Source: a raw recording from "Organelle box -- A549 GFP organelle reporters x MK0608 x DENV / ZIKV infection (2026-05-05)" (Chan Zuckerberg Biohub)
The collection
Live human A549 lung adenocarcinoma cells carrying one GFP organelle marker and one mCherry virus reporter are imaged with or without dengue or Zika virus, and with MK-0608 (an inhibitor of viral genome replication) or its solvent DMSO. Many fields are filmed per condition; nobody chose this one for what it shows, and it may be uneventful. Fields of one well may overlap and are not independent replicates.

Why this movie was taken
It belongs to the drug-without-virus arm (uninfected, MK-0608 30 µM), for comparison with uninfected and Zika-infected wells in DMSO. Top left: GFP-TOMM20, mitochondrial outer membrane (maximum projection, perhaps not the whole cell depth). Top right: label-free phase, one plane. Bottom left: mCherry pAL17, a Zika translocation sensor; from general knowledge, such sensors sit in the endoplasmic reticulum and move to the nucleus when cut by viral protease. Bottom right: merge, GFP green, mCherry magenta. Spinning-disk confocal, 0.353 µm per pixel, gamma 0.7, fixed contrast; bright parts can saturate. Four frames, at 0, 6, 12 and 18 h after the first; cells can move, divide or detach unseen between them. No bleaching, drift or focus correction.

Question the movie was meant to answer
In uninfected cells given MK-0608, do the mitochondria, the sensor's distribution or the cells themselves change over 18 h, and if so how?

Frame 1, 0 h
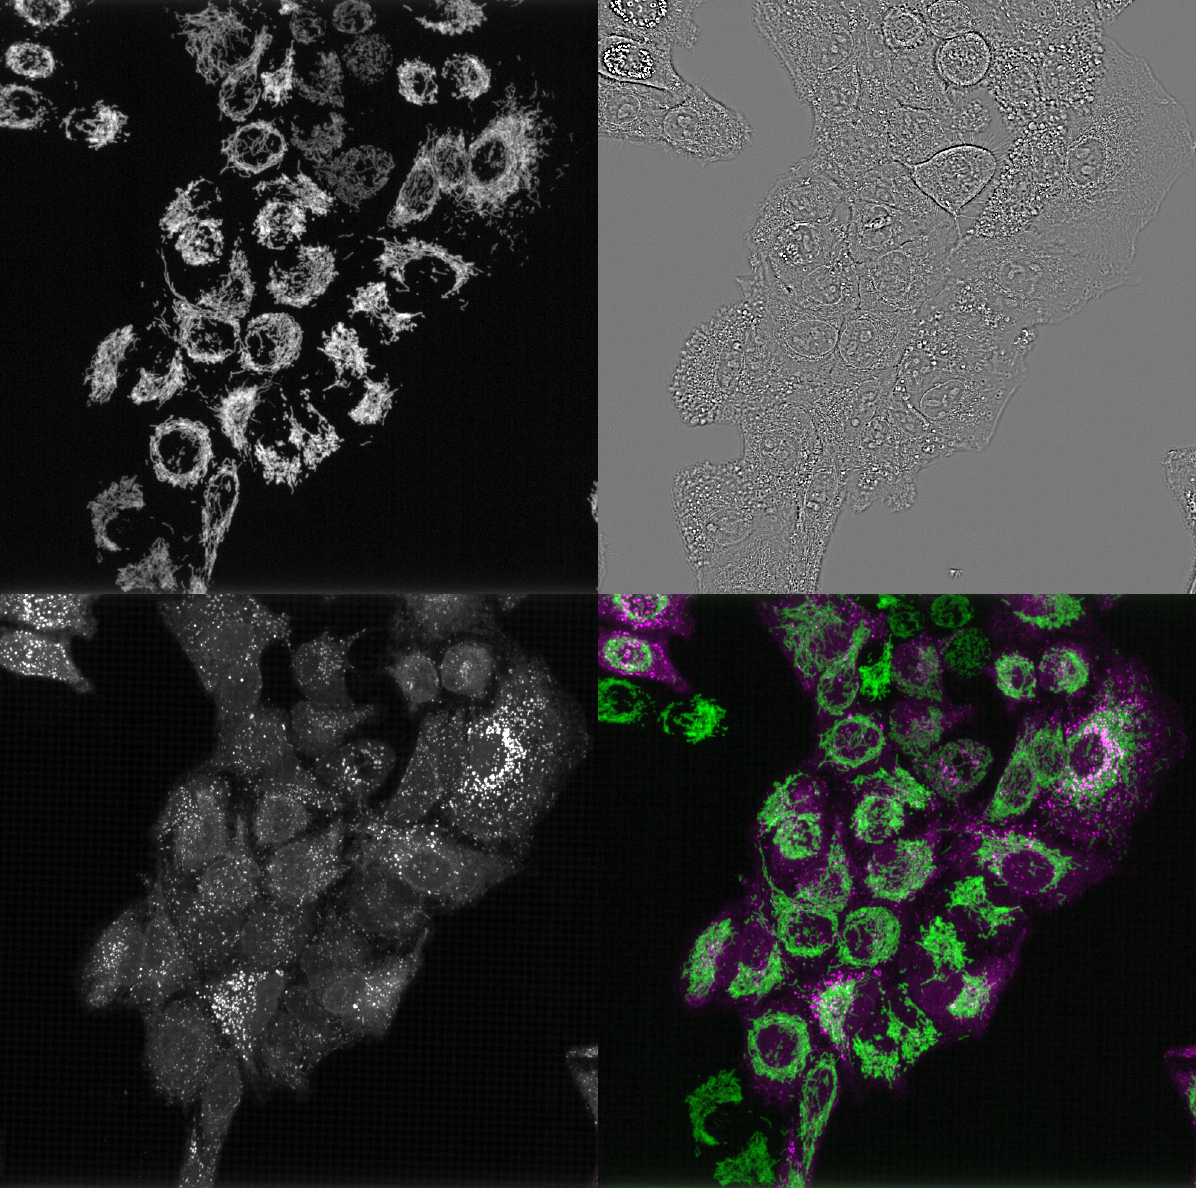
These A549 cells form an epithelial island, and the experiment asks whether MK-0608 alone disturbs them. The drug is a 2'-C-methyl adenosine analogue that, once phosphorylated, stops RNA synthesis by viral polymerases. Some related ribonucleosides are also used by the mitochondrial RNA polymerase, so mitochondria are a sensible place to look for off-target harm; a loss of respiratory proteins might appear only slowly, and TOMM20 reports the network's shape, not its respiration. With no viral protease present, the sensor should stay uncut and outside the nucleus.

At this first time point the cells look largely healthy. Most have threadlike, branched mitochondria packed in rings or crescents around the nucleus, with shorter pieces in a few cells and at the thin margin of the large spread cell. TOMM20 level varies between neighbours, probably through unequal expression of the tag. The sensor forms a faint cytoplasmic haze with many puncta, densest beside the nucleus in a few cells, and no nucleus clearly stands out as filled. The puncta may be lysosomes, where mCherry resists digestion, or aggregates; neither is marked here. Phase shows flat, adherent cells, some rich in granules or droplets, and a few rounder, refractile ones that could be preparing to divide or be poorly attached. The exposure time before this frame is not given, so this is not necessarily a pre-drug baseline.

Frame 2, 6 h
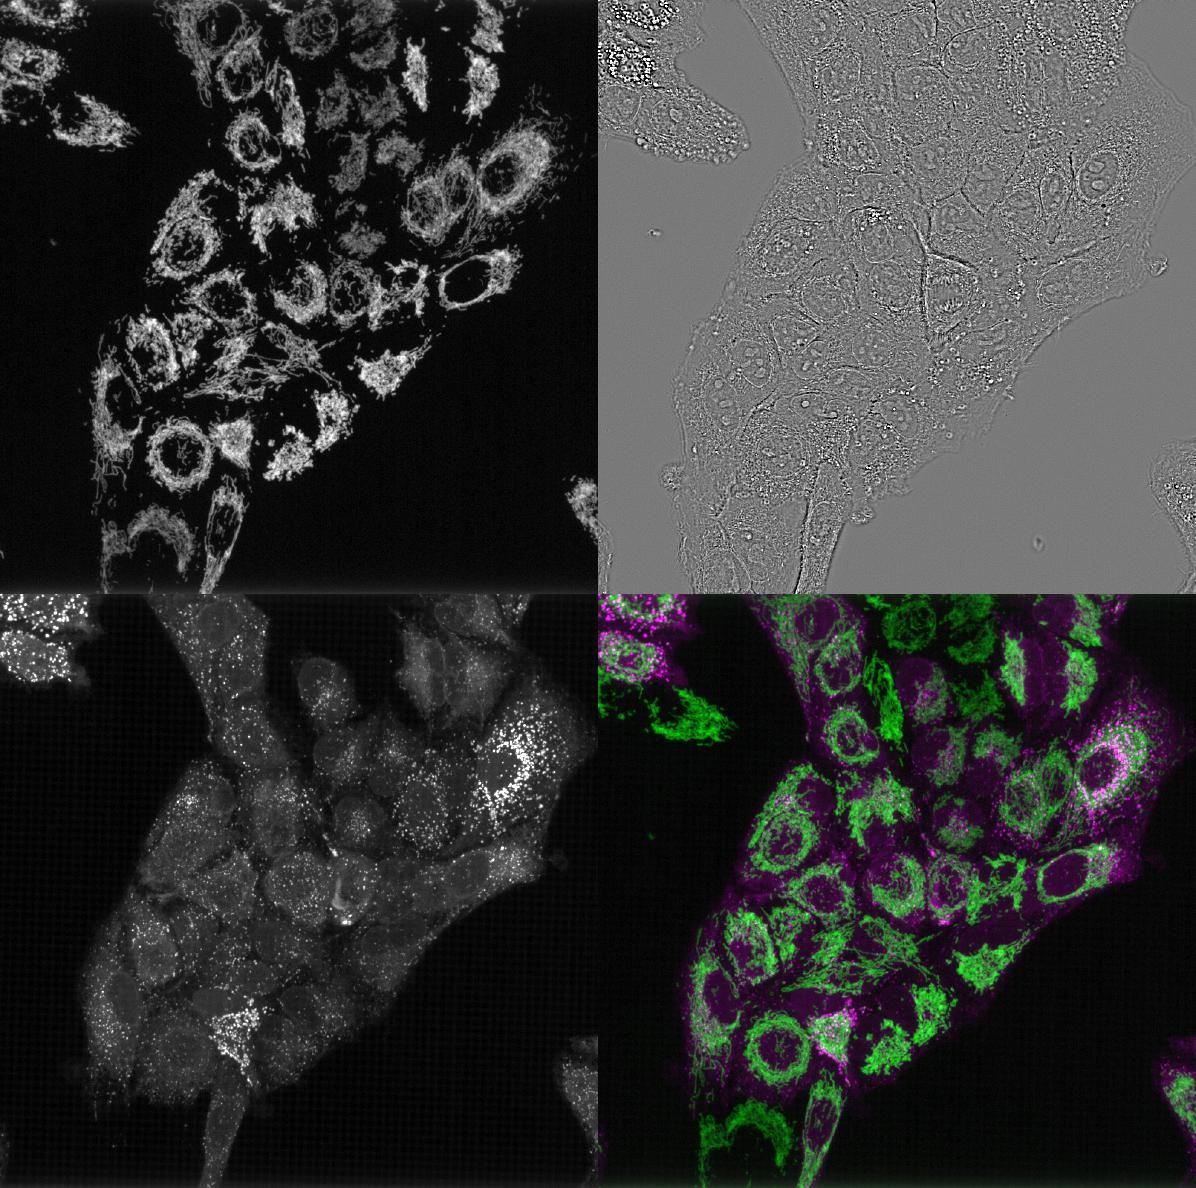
A cell in the middle of the epithelial island is most likely caught in late anaphase, so these cells can enter and progress through mitosis under MK-0608. In phase it has two facing, comb-like sets of what look like chromosome arms, each about 11 µm wide and about 11 µm apart, with a smooth, faintly striated zone between them, as expected of a spindle midzone. Its mitochondria, still threadlike, form a ring around this region, in keeping with their usual place at the spindle periphery (PMC8595210). DNA is not marked, so the stage is read from shape. The narrow ridges in phase are this cell's raised borders. The bright sensor streak lies inside the cell, bent around one chromosome set, and may be sensor-bearing membrane gathered at the spindle edge or an aggregate.

The island is also remodelling without visible collapse. Its cells have filled a notch in the left margin, probably by crawling and spreading. The two conspicuously rounded cells of 0 h are gone and flat, nucleated cells lie in their area; they may have respread or divided.

Mitochondria keep long threads in many cells, including newly stretched arrays in the lower centre, while cells near the lower margin still hold short pieces, as they did at 0 h. The sensor stays punctate, dense beside the nucleus in the large spread cell and in one cell near the lower margin, with no clear nuclear accumulation. Droplet-like granules are much sparser in phase; they may have been consumed or dispersed, or left this single focal plane.

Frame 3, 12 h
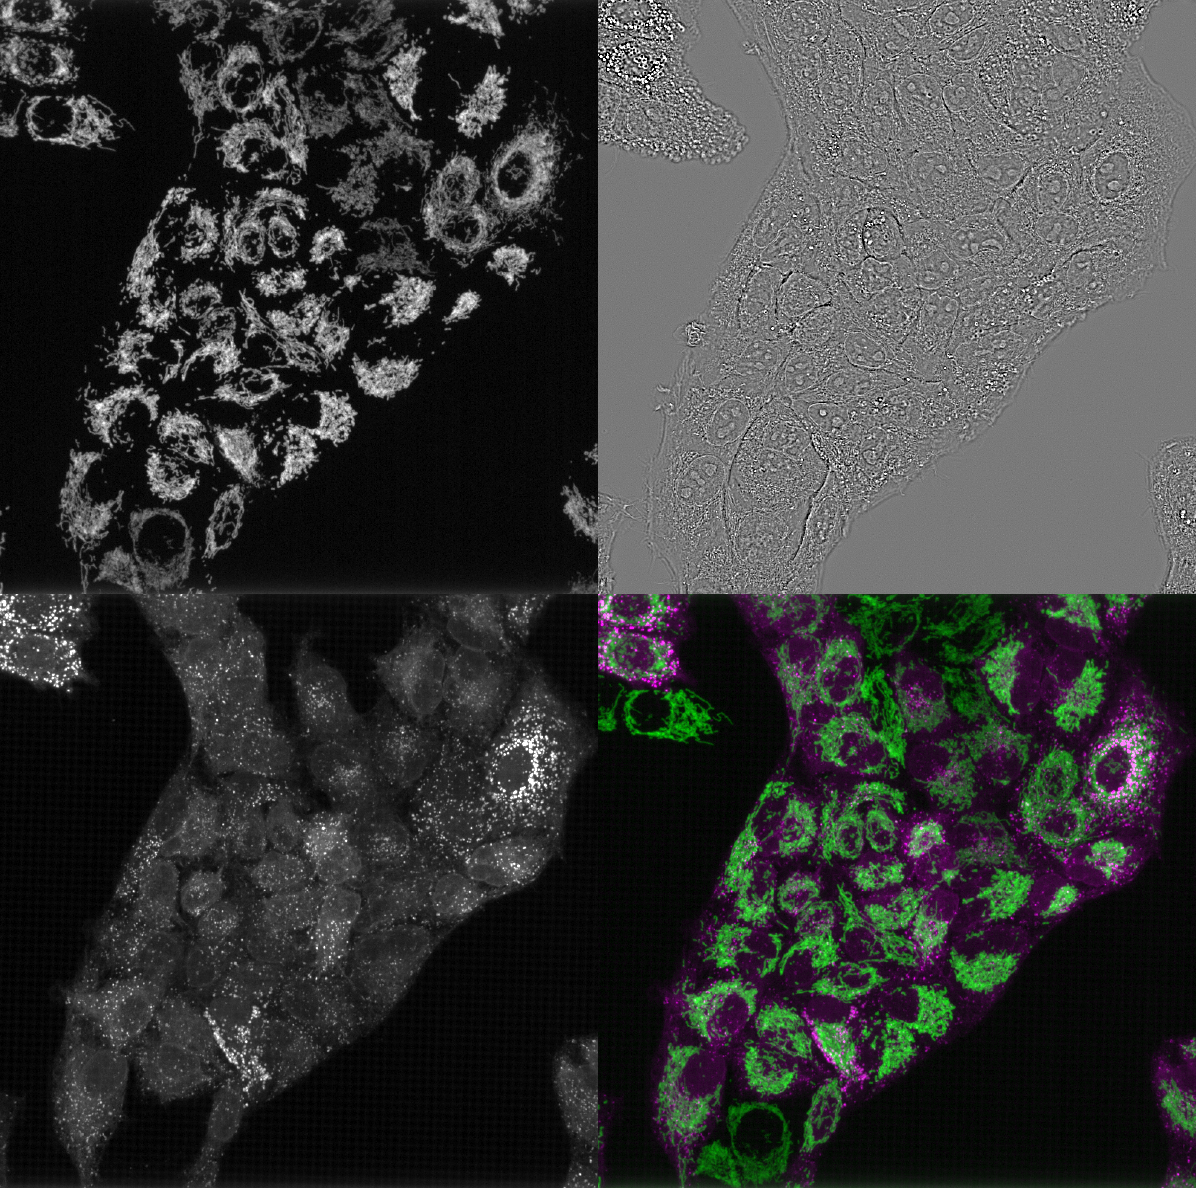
The epithelial island is gaining cells by division under the drug. Where the probable anaphase lay at 6 h, two adjoining cells now have nuclei along the same axis, with their mitochondria and bright sensor puncta on the outer sides, a mirror arrangement expected of daughters. Near the lower margin, a cell that had one nucleus and one wide mitochondrial ring at 6 h has been replaced by two adjoining nuclei with a separate cluster each, and a wide ring at the right-hand margin has likewise given way to two compact clusters. Lineages are inferred across the gap, but together these make proliferation much more likely than migration alone. Two small adjacent rings in the centre are less certain sisters, because one holds the granule cluster seen in that place since 0 h. The lower left margin has crept outward, so the cells are still motile, and they now cover about 67% of the field against 60% at 0 h.

Mitochondria in the crowded cells are mostly compact caps of short threads, with fewer wide rings than at 6 h. Packing or recent division could explain this without a drug effect; such caps are also common in uninfected DMSO fields, some from their first frame. Long threads persist in the large spread cell and its neighbours.

The ridge and sensor streak at the dividing cell are gone, as expected once it had divided. The sensor remains punctate; faint haze over some nucleus-sized areas probably reflects baseline or projected cytoplasm rather than protease cleavage.

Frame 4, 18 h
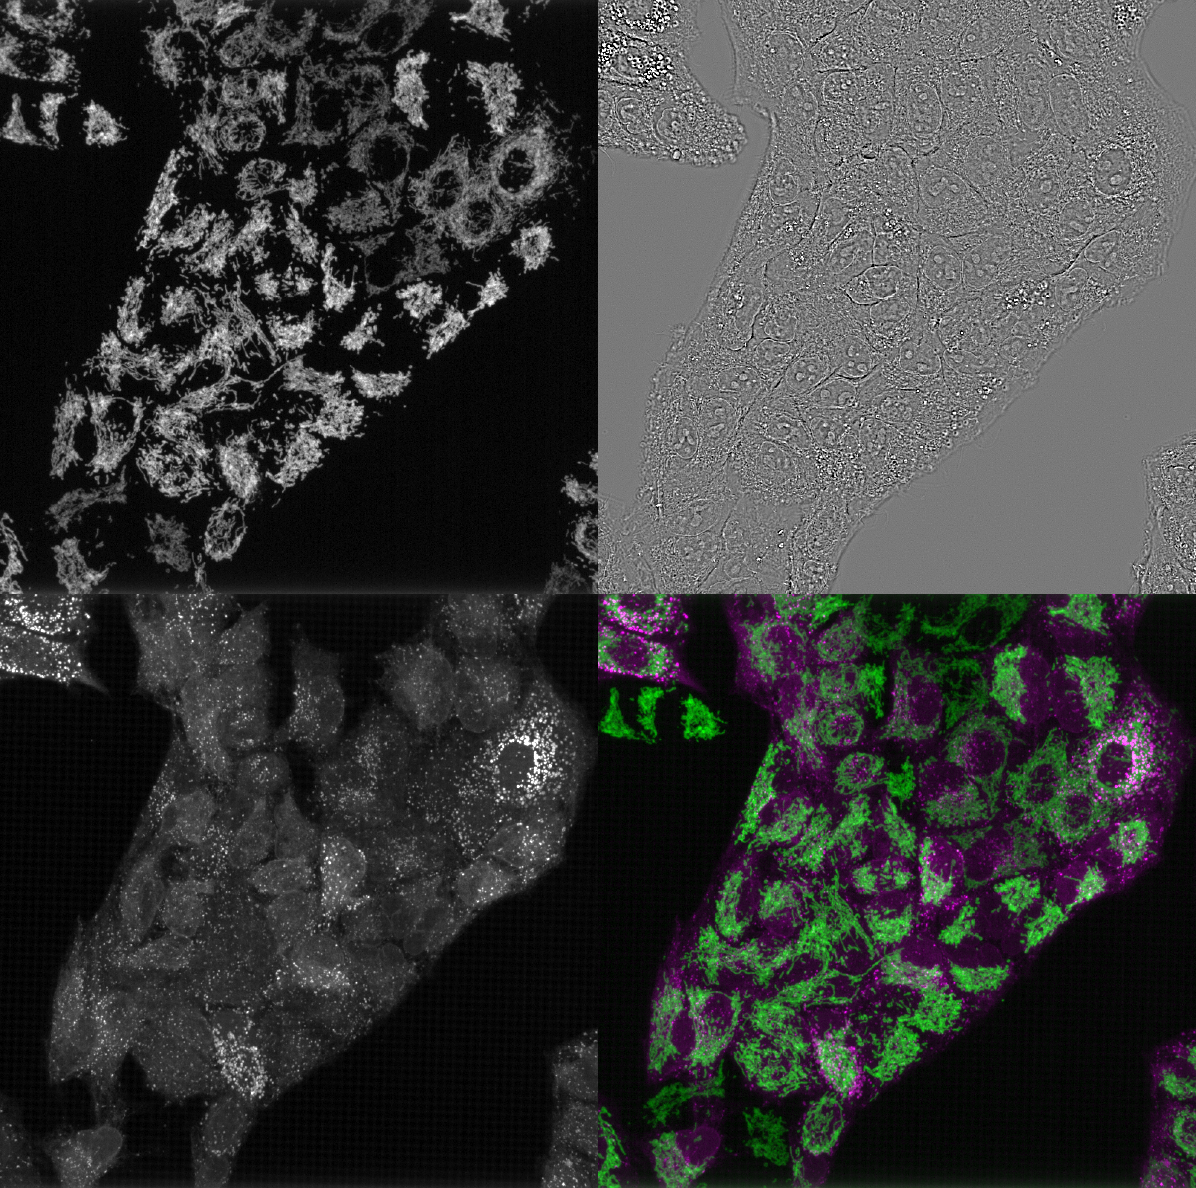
The epithelial island stays crowded, motile and attached under the drug, and now covers about 71% of the field. The two nuclei that replaced the wide-ring cell by 12 h remain side by side, as do the two compact cells at the right-hand margin, supporting division there. In the neighbouring colony, the sensor-poor cell's wide ring has become compact clusters beside two adjacent nuclei. This does not show a new division: two sensor-poor nuclei already lay side by side there at 0 and 6 h, and a neighbour shifting back into view would look the same. Near the lower margin, a dim wide ring has given way to small dim clusters, a possible further division.

Mitochondria in the crowded cells form dense, irregular clusters of mixed short pieces and threads. Free ends per length of network are about 9% commoner than at 0 h, but mitochondrial width is unchanged at this resolution, so at most the network is slightly more broken up and it is not swollen. Three uninfected DMSO fields changed by about -7 to +9% over the same time, so a change this small does not point to the drug. The larger right-hand cells keep fine networks and a few central cells have long threads.

The sensor stays punctate, and the large spread cell's nucleus remains dark. Haze over other nuclei gives no clear sign of cleavage; in a Zika-infected DMSO field, by contrast, many nuclei are plainly filled with sensor by this time. The cells stay flat, without widespread rounding or detachment, so this field shows no overt toxicity over 18 h.

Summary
A549 cells form a cohesive, motile epithelial sheet, their mitochondria arranged around the nucleus. MK-0608, once phosphorylated, blocks viral RNA polymerases. The triphosphate of the related 2'-C-methyladenosine is incorporated by purified human mitochondrial RNA polymerase and stops its chain (PMC3499576). TOMM20 would show a resulting change in network shape, but not lost respiration.

At 0 h most cells held threadlike mitochondria in rings or crescents, and a few were rounded or rich in granules. By 6 h the rounded cells were gone, the island had filled a marginal notch, granules were much sparser, and one central cell was most likely in late anaphase. By 12 h two adjoining cells, probably its daughters, lay there, a wide-ring cell near the lower margin had been replaced by two nuclei and two clusters, and many mitochondria formed compact caps. By 18 h crowded cells held mixed short pieces and threads, while larger cells kept fine networks. Cell-covered area rose from about 60 to 71% of the field. The sensor stayed punctate with faint haze, and the cells remained attached, without widespread rounding.

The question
Partly answered. Under MK-0608 the mitochondria become arranged more as caps and dense clusters than as wide rings as the cells multiply. The network itself changes little: free ends per length rise about 9% over 18 h with no thickening, and three uninfected DMSO fields vary by about -7 to +9%. DMSO cells also show caps. No drug effect on network shape is therefore evident, though a small one could be missed in so few fields. The sensor shows no nuclear accumulation in any frame, as in uninfected DMSO, whereas many nuclei in a Zika-infected DMSO field are filled by 12 to 18 h. The cells spread, rearrange and divide, without overt toxicity. There is no confirmed pre-drug frame, six-hour gaps hide most divisions and fast fission or fusion, and impaired mitochondrial transcription or respiration that leaves shape intact cannot be excluded.

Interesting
1. The large spread cell and one cell near the lower margin keep dense sensor puncta beside the nucleus in all four frames. These may be lysosomal mCherry, which is known to persist there (PMC3931630), or stable aggregates; persistence is clear, identity is not. A lysosome dye, a protease-resistance assay and antibody against the sensor's other end would test it.

2. The probable anaphase cell keeps threadlike mitochondria around its spindle region, although mitochondria are usually described as fragmented during mitosis (PMC8595210), and a bright sensor streak curves around one chromosome set. Confidence is good for anaphase, low for what the streak is. A DNA dye, an ER marker and imaging every few minutes, in drug and DMSO, would show whether this is ordinary for these cells.

3. Granules evident in many island cells at 0 h fall by 6 h and stay sparse, while the neighbouring colony retains many. They could be lipid droplets or vacuoles being consumed or cleared after handling or feeding. Two of three uninfected DMSO fields also lose them and another MK-0608 field does not, so the drug is an unlikely cause. Confidence in identity is low, since phase samples one plane. A lipid dye, z-stacks and frequent imaging from drug addition would test it.

